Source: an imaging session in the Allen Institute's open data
# A motor cortex neuron that was more active after its reward than while earning it

One neuron in the upper layers of a mouse's motor cortex was given control of a water spout. The more active the cell, the faster the spout approached. The spout arrived on 83 of 98 trials, which looks like mastery. Yet the cell was quiet for most of each trial, when its activity counted, and more active once the trial was over. Trials started at random moments would have finished sooner than the real ones.

The session shows no clear sign that the task redirected this patch of motor cortex. Its clearest signals concerned the mouth and the spout. Four neurons marked the start of licking. One of those stayed on for seconds after each drink. Three cells reacted when the spout pulled away, before any cue. The neuron in charge tended to brighten during licking, and about half of the spout's movement came from noise in its measured brightness.

## The circuit and the task

Layer 2/3 of primary motor cortex combines sensory, thalamic and other cortical input and feeds the deeper neurons that command movement. A brain–computer interface tests how flexible this layer is, by making reward depend on one chosen "conditioned" cell. In published work with this task, mice raised that cell's activity within tens of trials, more than that of its neighbours, and most of the spout's travel came from bursts in the last second before reward (Daie et al., 2026, bioRxiv preprint).

Here, 25 hand-picked cells were imaged 122 µm deep, near the top of layer 2/3, at 58 frames per second. The mouse was a water-restricted female, nearly nine months old. She carried the Ai230 transgene, which encodes the calcium indicator XCaMP-G and a light-gated channel that was not used. The records do not say which cell class expressed it, or how much training she had received. She sat head-fixed in a tube, so running could not be studied. The cells were recorded for 1.7 minutes at rest and then for 21 minutes in the task.

Each trial began with the spout retreating 7 mm, followed by a go cue. The conditioned cell then had 10 seconds to bring it back, at a speed set by how far the cell's brightness exceeded a fixed threshold. A lick after arrival released water, which the mouse collected 77 times. Licks registered only when the tongue touched the spout. After a success and a 3-second pause, the cell had to fall quiet briefly before the next trial could begin. The signal sent to the spout followed this cell closely, with a delay of about 40 ms.

Activity is given as percent fluorescence above a cell's resting level; noise alone reads about 2% on this scale. A "burst" is a sharp rise of at least 50%, presumably several spikes. Large bursts were brief, typically falling by half in 0.12 seconds.

## The conditioned cell is active at the wrong time

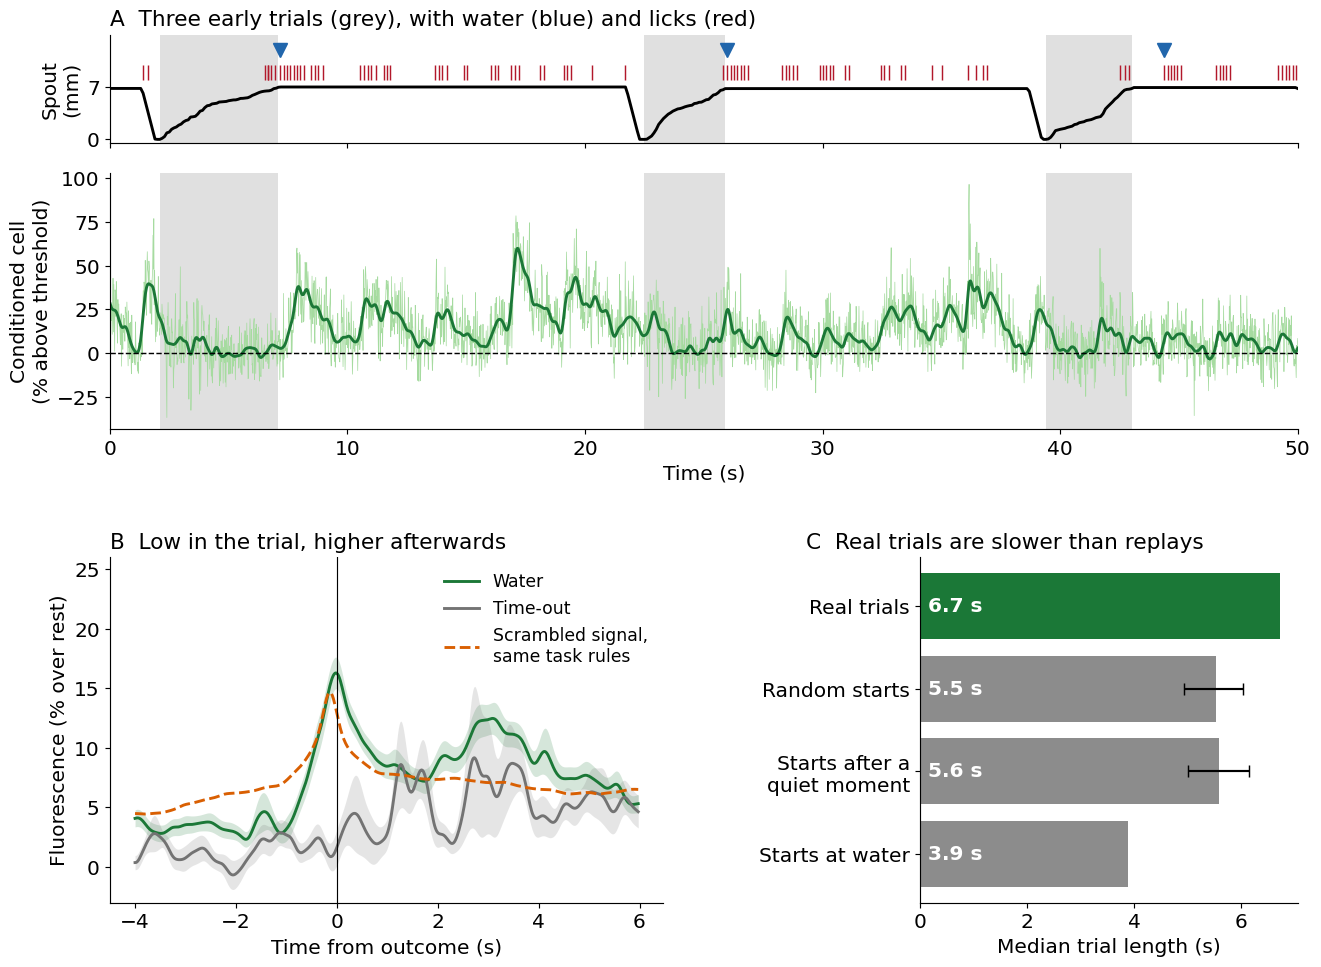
During trials, leaving out their last half second, the conditioned cell averaged 3% above rest. It climbed to 13% in the half second before water. In the three seconds after water it averaged 10%, exceeding its level in the trial on 66 of 76 occasions. Its output to the spout was twice as strong between trials as within them, so 64% of that output came when it could move nothing.

About half of the contrast is built into the task, which starts trials when the cell is quiet and ends them when it has been bright. A scrambled version of the cell's signal, put through the same rules, also peaked as the spout arrived, and went from 4% in trials to 8% afterwards.

The rules do not explain why the trials were so slow. Real trials took a median of 6.7 seconds. Replayed from random nearby moments they took 5.5 seconds, or 5.6 if they had to follow a quiet moment, and none of 2,000 such replayed sessions was as slow as the real one. Trials started at the moment of water took 3.9 seconds, against 6.1 for the real rewarded trials. Even the cell's resting activity before the task, when it was slightly brighter, would have delivered the spout every time.

The late activity also delayed the next chance to drink. After water, the wait for the cell to fall quiet lasted a median of 1.4 seconds and up to 11.5 seconds. These waits consumed 15% of the session.

From 1.5 to 3 seconds after water, the cell stood at 13% while the mouse was licking and at 5% when she paused. It also rose by about 4% after time-outs. The likeliest reading is that it receives input related to mouth movement or to the end of an attempt. The tongue usually first touched the spout within about half a millimetre of its goal, too late for such input to help much.

## Noise and a sinking baseline set the score

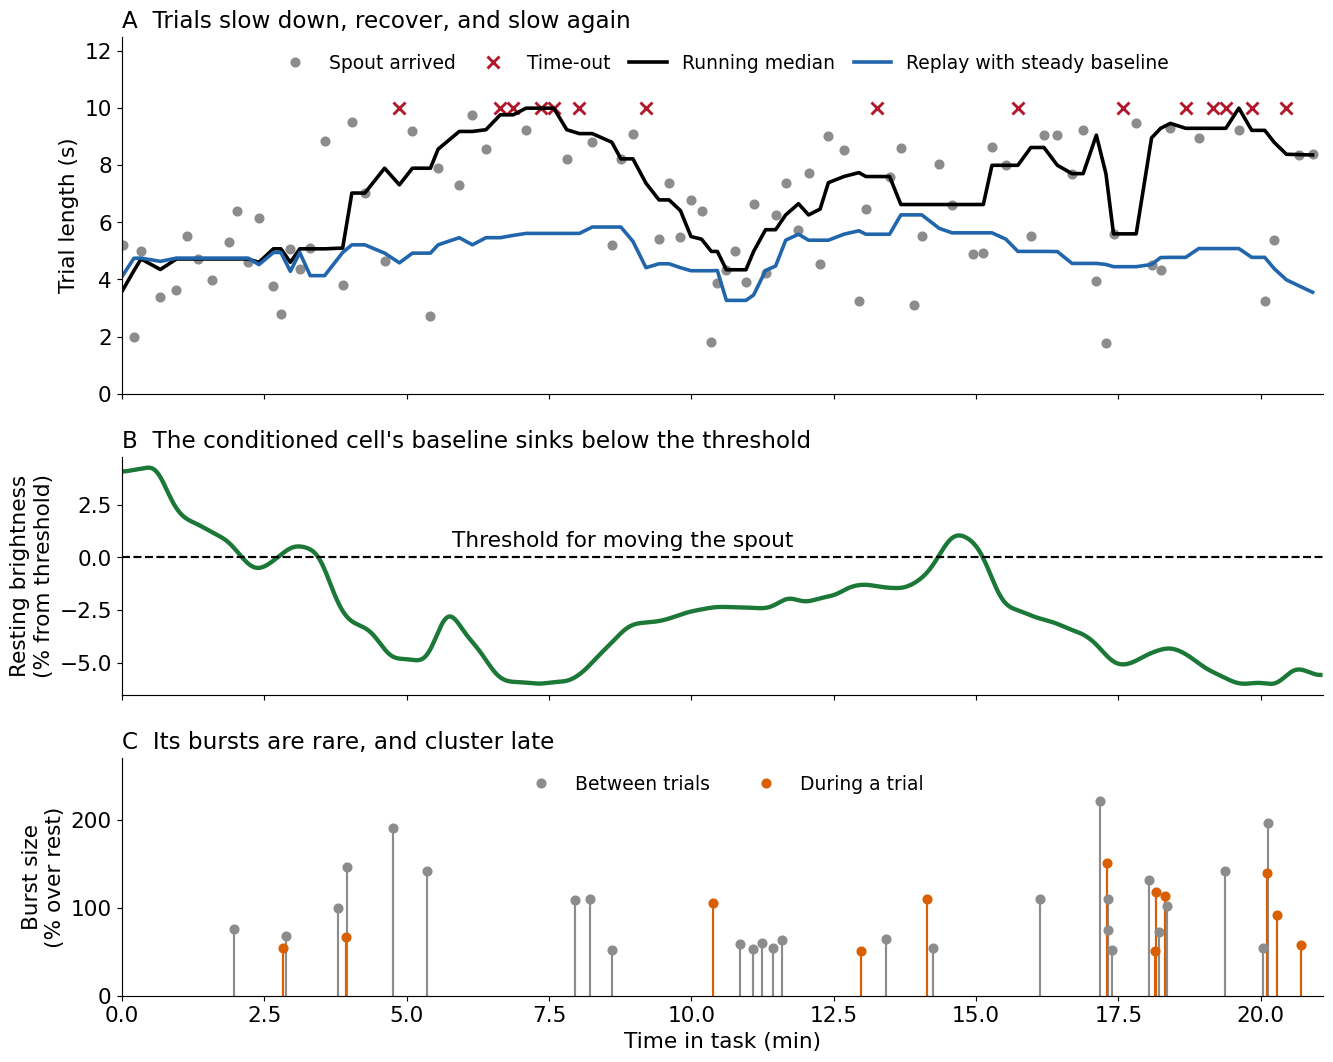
The spout mostly crept in. The last second of a successful trial covered a median of 17% of the distance, just what a constant speed would give. This is unlike the final rush described in mice that learn.

The reason is that the threshold lay almost exactly at the cell's resting brightness, and that brightness fluctuated by 10% from frame to frame, as expected from photon noise. Upward fluctuations pushed the spout forward, while downward ones could not pull it back. Averaging away the fastest fluctuations halved the drive and cut replayed successes from 79 to about 50. A simulated cell with only noise around the real cell's typical within-trial level succeeded on 68 of 98 trials. Made just 2 to 3% dimmer, it succeeded on about a quarter.

A loop like this is very sensitive to baseline. The first 20 trials all succeeded, in a median of 4.9 seconds. Of the last 20, only 14 did, and the median was 9.1 seconds. Between those periods the cell's resting brightness fell by 6%. Trials were about as slow during an earlier dip, from minute 5 to 9, and sped up as the baseline partly recovered. The other cells dimmed by a median of 12% over the session, which points to bleaching or a slow shift of the tissue. With the baseline held at its early level, the replayed cell succeeded on all 98 trials and took about as long at the end as at the start. A 10% cut in the spout's gain early in the session mattered much less.

The cell's activity within trials showed no reliable trend. So it neither learned detectably nor deteriorated. One plausible reason is that water usually came without any burst, which leaves a reward-driven learning rule little to select.

## Late bursts are the one hint of change

The conditioned cell was capable of much more. It produced 39 bursts, the largest more than tripling its brightness. All 11 trials that contained a burst succeeded, in a median of 3.8 seconds. Over the whole session, though, bursts supplied only 6% of the drive within trials.

In the last four minutes, as the baseline sank and time-outs returned, the burst rate rose from 1.3 to 4.1 per minute. This was the largest late increase among the 25 cells; the typical neighbour did not increase at all. Bursts now supplied 20% of the drive.

This could be the beginning of learning, prompted by a harder task. But the earlier hard stretch brought no extra bursts. Only 7 of the 17 late bursts fell within trials, although trials filled 61% of that time. And seven other cells had a similar threefold flurry at some point in the session, with nothing depending on them. The mouse may also have been losing interest: licks had fallen from 117 to 32 per minute since the start, and four of her six uncollected rewards came now. A passing change in state or excitability explains the bursts equally well.

## Four cells mark the start of licking

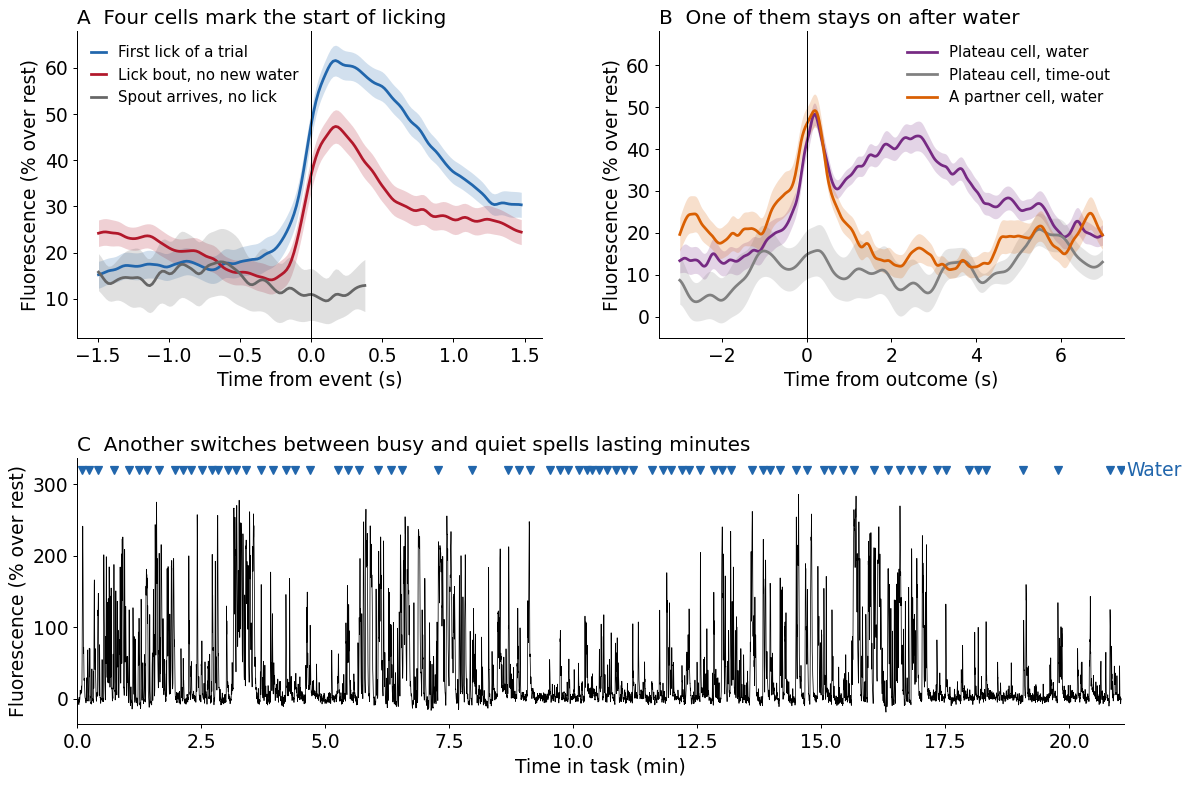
The strongest signal in the field came from four neurons that acted together and produced 43% of all bursts. At the first lick of a trial they rose by 27 to 70%. They did not need fresh water: in 76 lick bouts well separated from any delivery they rose by 12 to 54%. Nor did the spout's arrival excite them. On 17 trials when it arrived and the mouse did not lick at once, none rose by more than 2%.

Their rise began about 0.1 seconds before the tongue touched the spout, and their average peaked 0.1 to 0.2 seconds after. The tongue must already be moving before it makes contact, so this timing fits either a motor command or a copy of one.

The group was in place before the day's trials. Its members' average correlation with one another was 0.43, against 0.08 for a typical pair in the field. It was 0.41 away from licking and 0.40 in the rest period beforehand, although one of the six pairs was uncorrelated then. They shared almost no frame-to-frame noise, so they are unlikely to be repeated views of one cell.

The four did not need contact with the spout. At 37 moments when the brain shifted slightly sideways with no licks recorded, presumably because the mouse moved, the group averaged 36% above rest instead of 12%. The other cells changed by about one point. In 34 of those moments the spout was more than a millimetre from its goal, so the movement may have been licking at the air. Movement signals are known to be widespread in the mouse brain and strongest in motor regions (Wang et al., 2025, Nature Neuroscience). These four may share an input that announces the start of licking, or of movement more generally. The conditioned cell stood outside the group, with correlations of 0.12 or less away from licking, so this strong signal did little to move the spout.

## Two members keep their own, slower time

Three of the four cells fell back to half their peak within 0.8 seconds of water. The fourth dipped, climbed again to a broad plateau, and did not finally drop below half its peak until nearly four seconds had passed. From 1.5 to 3 seconds after water it stood 41% above rest, compared with 13% beforehand. At the same delay it stood at 8% after time-outs, and at 5% after the six arrivals that the mouse failed to collect.

The plateau did not scale with the number of licks. It was still 38% on the nine trials when licking had already stopped, although on two of those the cell was very active beforehand. It persisted throughout the session, even as the cell's resting brightness fell by a third. Water may not be essential, since the cell reached 66% after the one time-out on which the mouse licked at length. It could be following swallowing, chewing movements or arousal, none of which was measured.

It was also the brightest cell, three times the median, with a continuously varying signal where most cells gave isolated bursts. That suggests steady firing, and one guess is an interneuron. In other work, reward responses in motor cortex faded with training in pyramidal neurons but became more reliable in VIP interneurons (Lee et al., 2022, eLife). Nothing here establishes this cell's identity.

Another member, which alone produced 21% of all bursts, alternated between busy and quiet spells lasting minutes. In one busy spell it spent 51% of its time more than 50% above rest. It then dropped abruptly to 6% for the last four minutes. An earlier quiet spell was just as deep, although the mouse was licking more than in the busy one. These slow swings were only weakly related to lick rate or focal depth, and were partly shared with several other cells, with correlations up to 0.58. A change in posture, restlessness or neuromodulation could gate the cell in this way. A few minutes of observation could have labelled it either the dominant cell in the field or an ordinary one.

## The retreating spout is the event that opens a trial

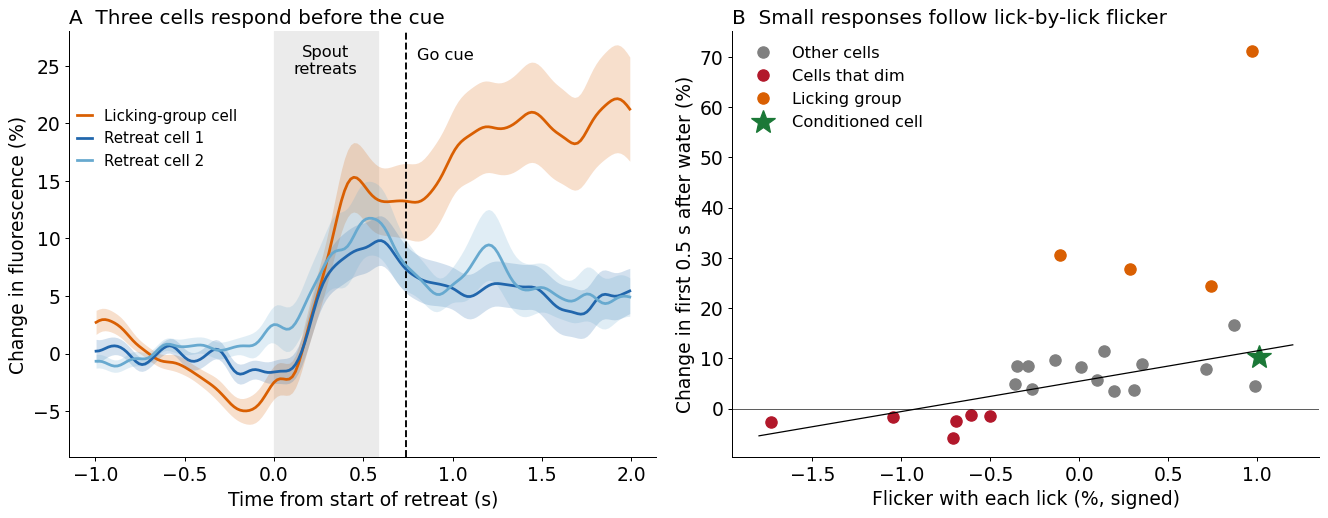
No cell showed a reliable new rise in the half second after the go cue. Three cells responded earlier, when the spout began to retreat. They rose by 6 to 10% and were halfway to their peak in about a quarter of a second, half a second before the cue. One belonged to the licking group and kept climbing into the trial. The other two peaked as the spout stopped. Averaged on the cue alone, they would seem to anticipate it.

Because the retreat waits for a quiet moment, these rises could have been a simple rebound. They were not: measured from their low point, the three cells rose by 9 to 15% after retreats that followed successes, but by only 1 to 2% after equally quiet moments with no retreat. The response was unreliable after time-outs, but 15 are too few for a firm comparison. The trigger could be whisker contact with the departing spout, the sound of its motor, or a movement the mouse made in reply.

One of the retreat cells was well correlated with the conditioned cell before the task, at 0.51. Daie and colleagues proposed that learning reroutes activity present before the trial towards the neurons that drive the spout. Cells like this one could supply such an early signal. Here the conditioned cell gained only about 3% at the retreat beyond its usual rebound, and this faded within the trial's first second.

## Apparent suppression is probably movement, and a few cells barely follow the task

In the half second after water, 18 of the 25 cells brightened reliably and six tended to dim, by 1 to 6%. It is tempting to see an excited population inhibiting its neighbours. But licking moves the brain, which can change a cell's measured brightness (Ryan et al., 2020, Journal of Physiology), and here the tissue shifted by about a micrometre in the first second of drinking.

Many cells flickered slightly with each lick, some in one direction and some in the other. The six that dimmed were exactly the six that flickered most strongly in the negative direction. Among the 20 cells other than the licking group and the conditioned cell, flicker predicted the response to water with a correlation of 0.70. The dimming cells also did not stop firing: they produced 25 bursts around water, where chance predicts 16, and three of them brightened by about 5% a second after it.

The same caution applies to the conditioned cell. Its first 10% rise after water, and a similar rise at lick bouts without water, were about what movement and shared background light would predict. Its later elevation of 6% was mostly not explained that way. The licking group's responses were far too large to be explained by tissue movement. Across the field, bursts were 2.4 times as frequent around water as by chance, so drinking did recruit real firing.

Most activity nevertheless had no measured cause. Licks, water and spout movement together predicted a median of 2% of a cell's variation in held-out stretches of the recording, and 19% at best, figures that noise holds down. Three cells showed no reliable increase to any task event. They were far from silent, each producing 27 to 59 bursts, with the largest reaching over four times resting brightness. They may serve limb or trunk movements that this task never asked for.

## What this session suggests

These are 25 selected cells in one mouse on one day, so the proportions are not a census of motor cortex. Within that limit, the circuit showed a clear order of events: a few cells answered the spout's retreat, an already coupled group fired as licking began, and one cell carried on for seconds after the drink. The long approach of the spout, which the task was meant to fill with purposeful activity, was the conditioned cell's quietest time. A high success rate did not mean that the cortex had taken control. Whether the late bursts would have moved into the trials, given longer and a more demanding threshold, remains open.

